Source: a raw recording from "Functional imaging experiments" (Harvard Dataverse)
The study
The authors use two-photon imaging of one mushroom body output neuron type per fly (MBON03, MBON04 or MBON22) in 27 tethered flies on an air-supported ball, before, during and after a second fly enters the arena. File labels are inferred to mean single-housed, group-housed, or single-housed with no second fly.

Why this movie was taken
It is one of many routine recordings, not chosen for its content. It is the last of five trials of one adult female, inferred group-housed, 2 h after the second fly entered and still together; the first, alone trial is the control. MBON22 (MBON-calyx) neurites express GCaMP6s and tdTomato. Three panels show one field: top, GCaMP6s (green, calcium); middle, GCaMP6s dF/F, black (0 or less) to pale yellow (1 or more), F0 being each pixel's 20th percentile; bottom, tdTomato (magenta, calcium-insensitive). Single plane, 0.386 µm/pixel, orientation unknown; 300 frames, 1 s apart, each a mean of 8 raw frames, aligned and smoothed. No timed stimulus; walking and encounters are not shown. Drift, deformation and bleaching are uncorrected, so changes shared with tdTomato may not be calcium. The authors excluded the first minute, suspecting an effect of scan onset.

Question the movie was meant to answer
Does calcium in MBON22 neurites change during this trial, where and when, and is any change absent from tdTomato?

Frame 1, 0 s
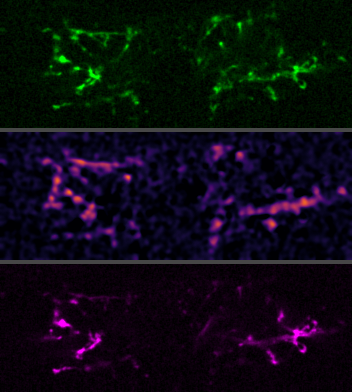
MBON22 is a mushroom body output neuron with dendrites in the main calyx, where projection neurons contact Kenyon cell dendrites, and in the posterior pedunculus and ventral lateral horn; its terminals reach the crepine on both sides of the brain (PMC4273437). It therefore samples the input stage, whereas most output neurons read Kenyon cell axons in the lobes. Excitation should raise cytosolic calcium and brighten GCaMP6s, while tdTomato reports only how much neurite is in the plane. With one averaged image per second, the recording can follow slow shifts in activity but not spikes.

The neuron's thin, beaded branches form two clusters about 65 µm apart. They could be bilateral crepine terminals or parts of dendritic arbors; with unknown orientation, nothing here settles which. Calcium signal starts above each branch's own low baseline in both clusters, with the brighter stretches of the long processes and scattered varicosities at roughly 0.3 to 0.6 dF/F. The rise is uneven: looped endings bright in both markers show little dF/F. This could be a shared calcium elevation, perhaps a response to scan onset, but arbor position, bleaching or the indicator's own photophysics could also make early values high. TdTomato's later course can test position, though not photophysics.

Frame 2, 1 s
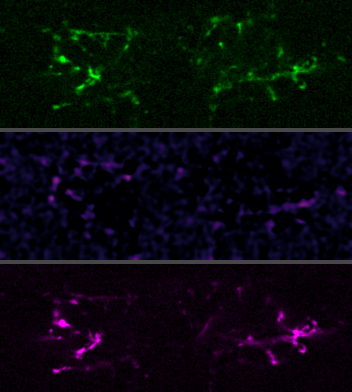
MBON22's GCaMP6s signal falls quickly and together in both clusters, as if the neuron were relaxing from an excited state present when the recording began. Within one second dF/F drops by well over half along the long processes and in most varicosities, which means a loss of about a quarter of their total GCaMP6s brightness. Weak signal, about 0.1 to 0.3, remains in parts of those processes and in a few varicosities. TdTomato keeps the same branches but is not quite steady, dimming by roughly 5 to 15% in them, so neurite leaving the plane or bleaching can explain only part of the drop.

GCaMP6s takes around a second to dim after calcium falls, so this speed fits reduced excitation followed by calcium removal through pumps and exchangers. A decline shared by separate clusters suggests a common drive ending, perhaps a brief response to scan onset. However, tdTomato cannot settle this alone: GCaMP6s may also lose brightness at first illumination through its own photophysics.

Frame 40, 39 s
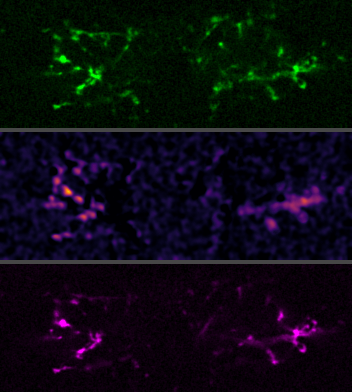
MBON22's GCaMP6s first sinks below its later resting level, then recovers, before the arbor moves at 39 s. By 4 s total GCaMP6s in both clusters is about 30% under its typical level, and the oblique process and upper arcs lose roughly half; it returns in steps, regaining the typical level near 26 s. The dF/F panel shows anything below its baseline as black, so this looks like rest. TdTomato falls only about 12% in those 4 s, so most of the dip is specific to GCaMP6s. The same fly, alone, also began dim and took about 15 s to climb, so a scan-onset effect is likelier than company: a neural response to the laser or indicator photophysics.

By 39 s dF/F reaches roughly 0.4 to 0.7 in several varicosities of one cluster and 0.3 to 0.4 along the other's main branch, while the oblique process and arcs stay low. TdTomato also brightens in the upper process, outer varicosities and main branch, by about 5 to 20%, and some patches sit beside their varicosities. Neurite entering the plane therefore explains much of this rise; a small calcium increase could add to it.

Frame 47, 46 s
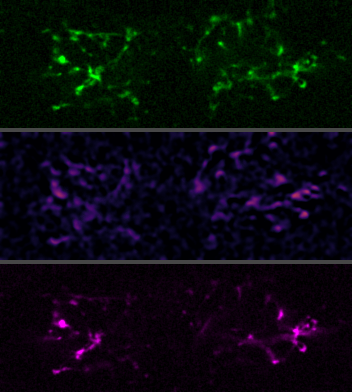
MBON22 probably did not simply turn a calcium rise on and off here; movement of the arbor through the optical plane explains much of the change. The strong patches persist to 41 s, weaken sharply by 42 s and are nearly gone by 44 s. As they fade, branches that were dim at 39 s, including the oblique process in one cluster and the upper arcs in the other, regain GCaMP6s signal. TdTomato in the other cluster's main branch and its junction becomes thinner and dimmer, and varicosities shift slightly.

At 46 s weak dF/F of about 0.2 to 0.4 appears across both clusters, reaching the upper branches. This could be a small shared calcium rise: total GCaMP6s climbs about 10% from 44 s while tdTomato changes less. However, several patches are crescents beside their varicosities, as displacement would produce, and the oblique process brightens in tdTomato too. Brain movement, perhaps from walking, is a plausible cause, though behaviour is not shown.

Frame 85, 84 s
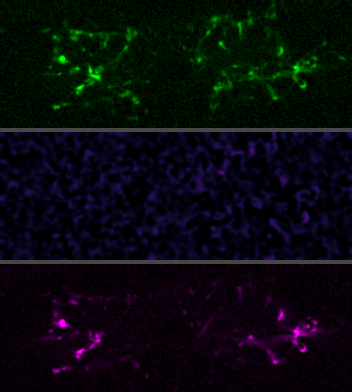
MBON22 is close to its resting calcium level at 84 s: dF/F is near zero across both clusters, apart from faint crescents at the looped endings. GCaMP6s still outlines the branches, as resting indicator should. Across the whole arbor GCaMP6s is about 11% lower than at 46 s and tdTomato about 5% lower, so the weak signal at 46 s may have included a small, shared calcium elevation that has since been cleared.

The path down was not smooth. Weak signal was still spread across both clusters at 52 s, but from 59 to 71 s it became concentrated in one cluster's outer varicosities and upper process and in the other's main branch, while the oblique process dropped to baseline. At 76 s, and more strongly at 81 to 83 s, the opposite set appeared: the oblique process, the upper arcs and a varicosity beside the looped endings. TdTomato follows both patterns, with the upper process and main branch strengthening at 71 s and that varicosity at 81 s, so the arbor moved through the plane, perhaps with brain motion. Local calcium entry could contribute, but these patches cannot be counted as activity with confidence.

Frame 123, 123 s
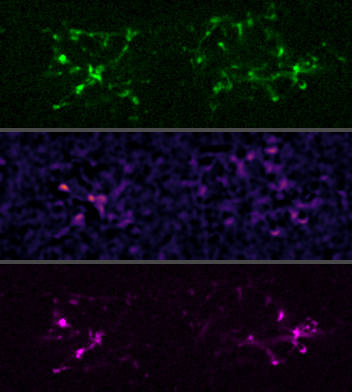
MBON22's apparent rises here mostly follow movement of its arbor, and by 123 s displacement again dominates. At 98 s dF/F of about 0.2 appears along branches of both clusters; at 101 s the upper process, outer varicosities and junction of one cluster and the other's main branch brighten much more, then return to near baseline by 104 s. TdTomato in those branches is raised by about 10 to 20% at the same moments, so neurite entering the plane explains much of this.

A different rise, about 0.3 to 0.5, peaks at 117 s in one cluster's oblique process and junction and the other's upper arcs, then fades in the oblique process by 123 s. TdTomato brightens there too, but total GCaMP6s is slightly up while total tdTomato is lower, so modest calcium entry remains possible.

At 123 s the brightest patches cap varicosities and adjoin dark gaps, as displacement would produce. They lie on opposite edges in the two clusters, and tdTomato shifts in opposite directions by about 0.2 µm in each, suggesting that the brain rotated or deformed. These patches should not be counted as activity.

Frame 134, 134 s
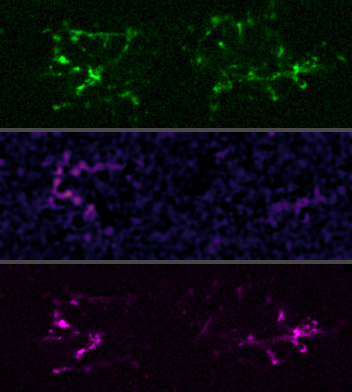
MBON22 shows no convincing change in calcium here; its arbor more likely shifts between two positions, exposing different branches to the optical plane. The 123 s patches largely vanish by 125 to 127 s, then return at 129 to 132 s in nearly the same places, beside the same varicosity and at the junction, with weak signal in the oblique process and the other cluster's upper arcs. That repeat supports displacement.

Between 132 and 134 s the pattern flips. Outer varicosities and the upper process in one cluster, and the main branch in the other, rise to about 0.3 to 0.5, while the oblique process and upper arcs fall. TdTomato changes too: the outer varicosity lengthens, small beads near it strengthen, and the link to the other cluster's lower ending thins.

This resembles the 39 s and 59 to 71 s patterns, strengthening the movement reading for those. Brain motion, perhaps from walking or muscle contraction, is a plausible cause; a small local calcium rise remains possible.

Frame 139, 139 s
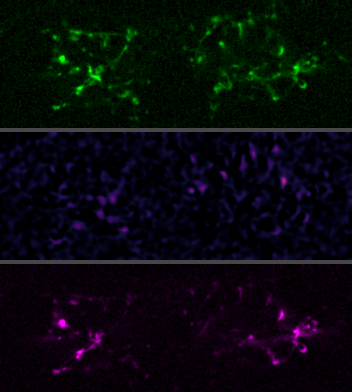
MBON22 stays near its resting calcium level here, and its arbor appears to drift back from the 134 s position. The dF/F along the outer varicosities and upper process of one cluster falls almost to background by 135 s, returns weakly at 136 s, then shrinks to thin edges and small caps. By 139 s the oblique process and junction, along with the other cluster's upper branches, carry scattered signal of about 0.2 to 0.5.

TdTomato changes alongside: the elongated outer varicosity becomes compact and round, nearby beads weaken, and the upper process dims and breaks up. Because that marker does not sense calcium, neurite leaving the optical plane explains much of this loss. GCaMP6s decay could contribute, but the return of the opposite branch pattern supports displacement, as earlier notes proposed. The brightest remaining spot, a varicosity in the other cluster, is also strong and slightly reshaped in tdTomato, so it is not secure evidence of local calcium entry.

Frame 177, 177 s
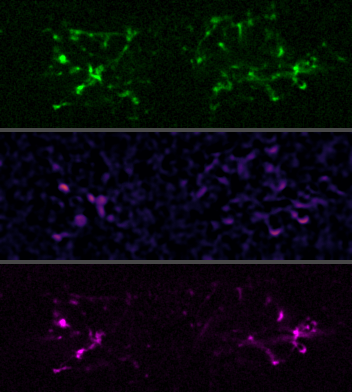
MBON22 shows no convincing sustained calcium response here; its arbor more likely moves through positions seen earlier. From 146 to 148 s the oblique process and upper arcs darken while the outer varicosities and the other cluster's main branch stand out alone. Background in both channels falls by up to half then, which deepens the contrast, but total GCaMP6s also dips by about 10% while tdTomato holds, so a brief shared fall in calcium is possible. By 152 s signal around the outer varicosities and looped endings reaches about 0.3 to 0.4 in both clusters. It spreads as broad halos around the thickest neurites, so slight defocus could add to any calcium recovery.

By 158 s the outer varicosities, upper process and main branch dominate, while the oblique process stays low, repeating the 134 s pattern. This has largely faded by 164 s. At 171 s the oblique process and junction return with the upper arcs, the opposite pattern.

At 177 s signal caps the upper edge of one cluster's large varicosity but the lower edges of the other's looped endings, as at 123 s. The two clusters shift in opposite directions in tdTomato, by about 0.1 and 0.2 µm, which supports rotation or deformation of the brain, though modest calcium at the junction cannot be excluded.

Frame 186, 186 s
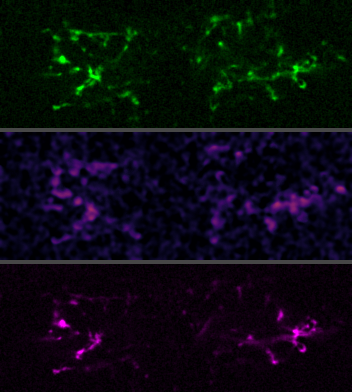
MBON22 most likely swings through the same movement cycle again, though a small shared calcium rise may ride on its last phase. The opposed edge caps of 177 s fade by 180 s, while the upper arcs of one cluster strengthen to roughly 0.3 to 0.6 by 181 s, as that cluster's main branch and looped endings show dark gaps. Two seconds later the arcs have weakened and signal gathers around the looped endings. By 186 s it fills the main branch at about 0.4 to 0.5, along with the other cluster's outer varicosities and upper process, while the oblique process stays low.

TdTomato repeats its 134 s changes: the outer varicosity lengthens, nearby beads strengthen and the link to a lower ending thins. Neurite entering and leaving the plane therefore explains much of this pattern. However, signal at 186 s also includes the junction and several finer branches, a wider spread than at 134 s, so modest calcium entry from shared calyx input remains possible.

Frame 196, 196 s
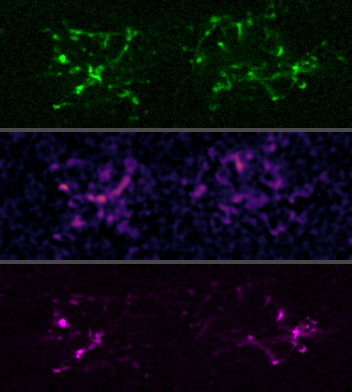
MBON22 may add a brief, shared calcium rise to its arbor's movement here, strongest around 193 to 195 s. The 186 s signal is largely gone by 188 s, and only weak, shifting patches follow. At 193 s the outer varicosities, upper process and junction of one cluster reach about 0.4 to 0.5, while the other cluster's main branch brightens. By 194 s that cluster's upper arcs have risen too, although the main branch is still elevated. Total GCaMP6s in both clusters climbs by about 10% from 188 to 193 s, against about 5% for tdTomato, which modestly favours calcium entry, perhaps from common calyx input; an intermediate position of the arbor contributes as well.

By 196 s the oblique process and the upper arcs dominate as the upper process and main branch fade. TdTomato shows the outer varicosity rounding, nearby beads weakening, the oblique process strengthening and the link to the other cluster's lower ending becoming continuous, so this final switch is mainly displacement, reversing the 134 s change. GCaMP6s still stays high across the arbor while tdTomato drops, so lingering calcium may contribute.

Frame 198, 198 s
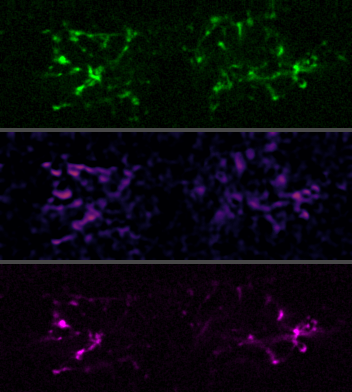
MBON22's arbor probably swings back toward its 134 s position within two seconds, perhaps with a small shared calcium rise on top. In one cluster the oblique process and junction lose much of their dF/F, while the upper process, outer varicosities and lower branches gain signal by 197 s and hold roughly 0.3 to 0.5 at 198 s. In the other, the upper arcs weaken as the main branch and looped endings rise. TdTomato beads near the outer varicosity strengthen and the link to a lower ending thins again. Signal on that varicosity also moves from its upper to its lower edge as the tdTomato spot shifts slightly the same way.

At 197 s both branch sets carry signal during the switch, which weakens my use of their overlap at 193 to 194 s as evidence for calcium. The spread at 198 s, including looped endings that stay similar in tdTomato, still allows modest calcium entry from common calyx input.

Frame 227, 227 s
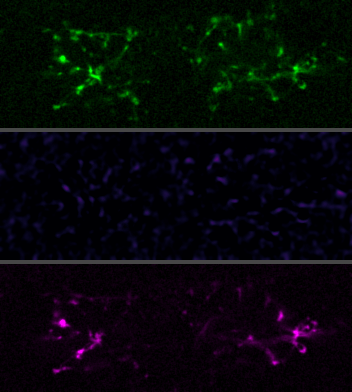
MBON22 falls to a low resting level by 227 s, after two brief rises that do not last. The 198 s signal fades to a weak haze by 203 s, including at the looped endings, where GCaMP6s dims by about 8% and tdTomato by about 6%. That fade is therefore at least partly movement, with room for only a small cleared calcium elevation.

The upper arcs of one cluster reach about 0.3 to 0.5 at 213 s, fall close to baseline by 217 s, rise again at 222 s and are low by 227 s. The other cluster answers differently: mainly outer and lower branches at 213 s, then the oblique process and scattered varicosity edges at 222 s. TdTomato shows the same branch pattern each time, and at 222 s dark gaps and edge caps flank the looped endings, as displacement would produce. Both rises are therefore largely movement.

Underneath them, total GCaMP6s in both clusters slips by about 10% from 203 to 227 s while total tdTomato barely changes. This could be a slow fall in resting calcium shared by the two clusters, perhaps from weaker calyx drive, though background also dropped slightly.

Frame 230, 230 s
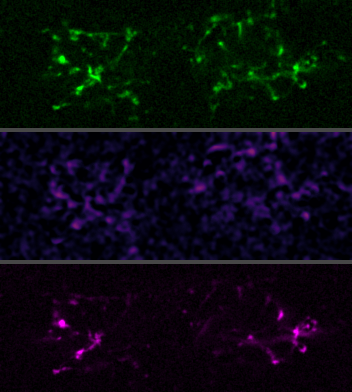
MBON22 may begin a small, shared calcium rise here, while its arbor also moves back toward the position that exposes the oblique process and upper arcs. From near baseline at 227 s, weak patches appear at 228 s in one cluster's upper process and outer varicosities and the other's main branch. By 230 s dF/F reaches roughly 0.2 to 0.4 in the oblique process, junction and lower varicosities of the first cluster, and in the second's upper arcs and looped endings.

Total GCaMP6s in both clusters recovers by about 15% in these three seconds, while total tdTomato changes by only a percent or two. This is one of the clearer hints of calcium entry, compatible with shared calyx input. Movement still shapes where it appears: the oblique process and a faint upper-arc branch strengthen in tdTomato, a looped ending changes shape, and several patches cap varicosities beside dark gaps. A weak haze between the second cluster's branches also extends outside both clusters and rises in the tdTomato channel too, so background light or offset explains it better than calcium in unresolved neurites.

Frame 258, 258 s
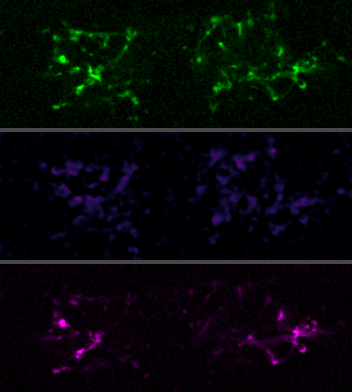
MBON22 probably stays near resting calcium while its arbor moves again, ending with a weak signal shared by both branch sets. The 230 s pattern gives way by 235 s to about 0.4 to 0.6 dF/F along one cluster's main branch and junction, which fades by 239 s. The upper arcs return from 244 s. By 249 s they are joined by the other cluster's oblique process and junction, while a dark gap follows the main branch beside a bright band, as displacement would produce.

At 258 s about 0.1 to 0.3 dF/F covers the oblique and upper processes, arcs, main branch and looped endings together, with no general tdTomato brightening. Background falls by about a third in both channels in this frame, which makes the field outside the neurites black. Above that background, total GCaMP6s is only a few percent higher than at 249 s, as is tdTomato. The neuron is therefore seen at an intermediate position with little or no new calcium entry; dark centres in some varicosities also fit movement blur within the averaged frame.

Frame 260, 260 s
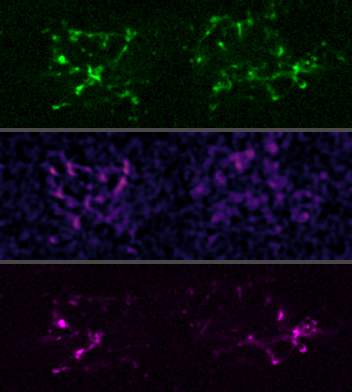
MBON22 shows no convincing new calcium rise here. By 260 s weak dF/F of about 0.1 covers the whole field, including tissue well outside both clusters, where the neuron has no visible neurites. The field outside the neurites brightens in the tdTomato channel at the same time, which calcium in one neuron could not do, so stray light or a background offset, amplified by the low baseline there, is more likely. It also lifts the apparent signal on dim branches.

On top of this haze, one cluster's oblique process reaches roughly 0.4 to 0.5 and the other's upper arcs about 0.4, while the latter's main branch loses its 258 s signal by 259 s. In the first cluster, narrow streaks run along the same side of several varicosities, and the cluster moves about 0.1 to 0.2 µm that way in tdTomato, so displacement explains much of the pattern. Modest local calcium in the oblique process or upper arcs cannot be excluded.

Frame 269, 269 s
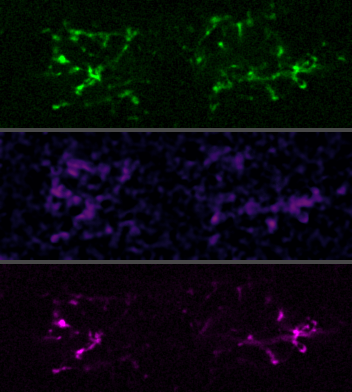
MBON22's arbor most likely moves part of the way back toward its 134 s position here, perhaps with a slight calcium rise. Through 263 s, one cluster's oblique process and the other's upper arcs keep their signal while fading. By 266 s the second cluster's main branch reaches about 0.4 to 0.5 dF/F; it weakens at 267 s and holds roughly 0.3 to 0.4 at 269 s. By then the first cluster's outer varicosities, upper process and junction carry about 0.3, and its oblique process is low.

TdTomato again shows the outer varicosities strengthening and the main branch brightening by several percent, although the link to a lower ending is still continuous. Fine processes low in the first cluster also become traceable in GCaMP6s, one faintly in tdTomato, as neurite entering the plane would do. The 269 s signal fills the looped endings, where tdTomato gains only about 4%, so weak calcium entry remains possible.

The field-wide haze nearly clears at 263 s, returns at 265 s and drops again by 266 s, in both channels, supporting a background origin.

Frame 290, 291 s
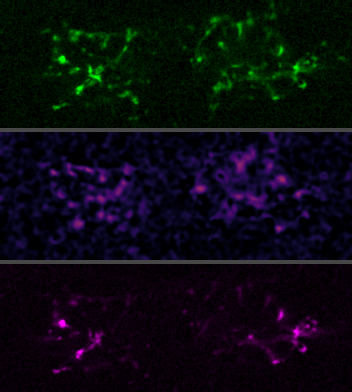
MBON22's arbor moves strongly through the plane around 273 s, perhaps with some calcium, then back toward the position exposing the oblique process and upper arcs. At 273 s one cluster's outer varicosities, upper process and junction reach about 0.5 to 0.7 dF/F, along with the other's main branch, and by 276 s much of this is gone. TdTomato changes with it: from 269 to 273 s the upper process, outer varicosities and main branch brighten by about 15% and the link to a lower ending breaks, then all of this reverses. Neurite entering the plane therefore explains most of the rise, and a calcium contribution is not needed.

Thin edge bands at 279 s fit a further shift, with the two clusters displaced in opposite directions by 0.2 to 0.3 µm. By 291 s the oblique process and upper arcs hold about 0.3 to 0.5, while the main branch is weak toward the looped endings. TdTomato shows the outer varicosity rounder, nearby beads weaker and the upper process dimmer. A ring around one varicosity also fits defocus.

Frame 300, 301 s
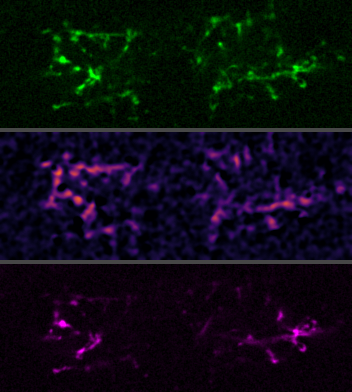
MBON22 may raise its calcium briefly near 295 s, before its arbor swings once more toward the 134 s position as the recording ends. One cluster's oblique process and the other's upper arcs strengthen to about 0.4 to 0.6 dF/F at 292 to 294 s. At 295 s signal spreads to nearly all branches of both clusters, and total GCaMP6s rises about 7%, then falls about 12% by 298 s. Total tdTomato rises about 4% and slips about 2% over the same steps, although its branch pattern shifts. Clearance of a small, shared calcium rise is therefore possible, with movement contributing.

By 301 s the outer varicosities, upper process and junction of the first cluster reach roughly 0.5 to 0.7, as does the second's main branch, while the oblique process darkens. TdTomato shows the outer varicosity lengthening, the main branch strengthening and the link to a lower ending breaking, so neurite entering the plane explains much of this.

Across the trial, the branch patterns of GCaMP6s follow those of tdTomato almost second by second, so they report movement. Small rises and falls shared by both clusters remain possible calcium changes, but none is cleanly separated. The opening fall and recovery, much larger than in tdTomato, probably reflects scan onset.

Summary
MBON22 dendrites sample sensory input in the calyx, and its terminals reach the crepine on both sides (PMC4273437); which arbor is imaged is not known. Excitation should raise calcium and brighten GCaMP6s, whereas tdTomato reports neurite in the plane. Both clusters began high, lost about a quarter of their GCaMP6s within one second, fell about 30% below their typical level by 4 s and recovered by about 26 s. TdTomato fell only about 12% in those 4 s. The same fly's alone trial also began dim and climbed for about 15 s, so scan onset, not company, is the likelier cause.

After that, most bright patches were movement. In one set (39, 101, 134, 186, 273, 301 s), one cluster's upper process and outer varicosities brightened with the other's main branch. In the other (81-83, 117, 171, 196, 249, 292-294 s), the oblique process and upper arcs dominated. TdTomato showed matching pattern changes (correlation 0.98 for the two main patterns). Edge caps, as at 123 and 177 s, came with opposite shifts of a few tenths of a micrometre in the two clusters, as rotation or deformation would give.

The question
The movie answers this only partly. The largest GCaMP6s change not matched in tdTomato is the opening fall and recovery, inside the authors' excluded minute. Later, local patches are mostly shared with tdTomato. What is not shared is small and arbor-wide: the GCaMP6s-to-tdTomato ratio varies by about 4% together in both clusters. Candidates are the rises at 117 s, 190-198 s, 227-230 s and 295 s, and dips near 147 s and 217-227 s. Background also fell during the two dips, and depth motion could contribute throughout. No abrupt, sustained elevation appears; GCaMP6s drifts up about 6% from the second minute to the last as tdTomato falls about 10%, but the alone trial does the same. Nothing here can be linked to company, because behaviour is not shown and the alone trial varies at least as much.

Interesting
1. The arbor moves continuously along at least two directions, one within and one probably through the plane, rather than switching between two fixed positions. Walking, muscle contraction or posture could drive it. I am confident of the movement, not its cause. Synchronised behaviour video and fast volumetric imaging would test it.

2. The small ratio changes are shared by both clusters (correlation 0.95) and are mostly not predicted by tdTomato patterns. They could be slow calcium changes across the neuron, or a detector or depth effect. Confidence is low to moderate. Volumetric imaging with a calcium-insensitive GFP control would test it.

3. A straight process in one cluster is visible in tdTomato with little matching GCaMP6s, whereas the other cluster's oblique process is clear in GCaMP6s but faint in tdTomato. Compartments may differ in resting calcium or indicator distribution, or another structure may contribute. I am moderately sure of the mismatch, unsure of its meaning. Anti-GFP and anti-tdTomato staining with single-cell tracing would test it.

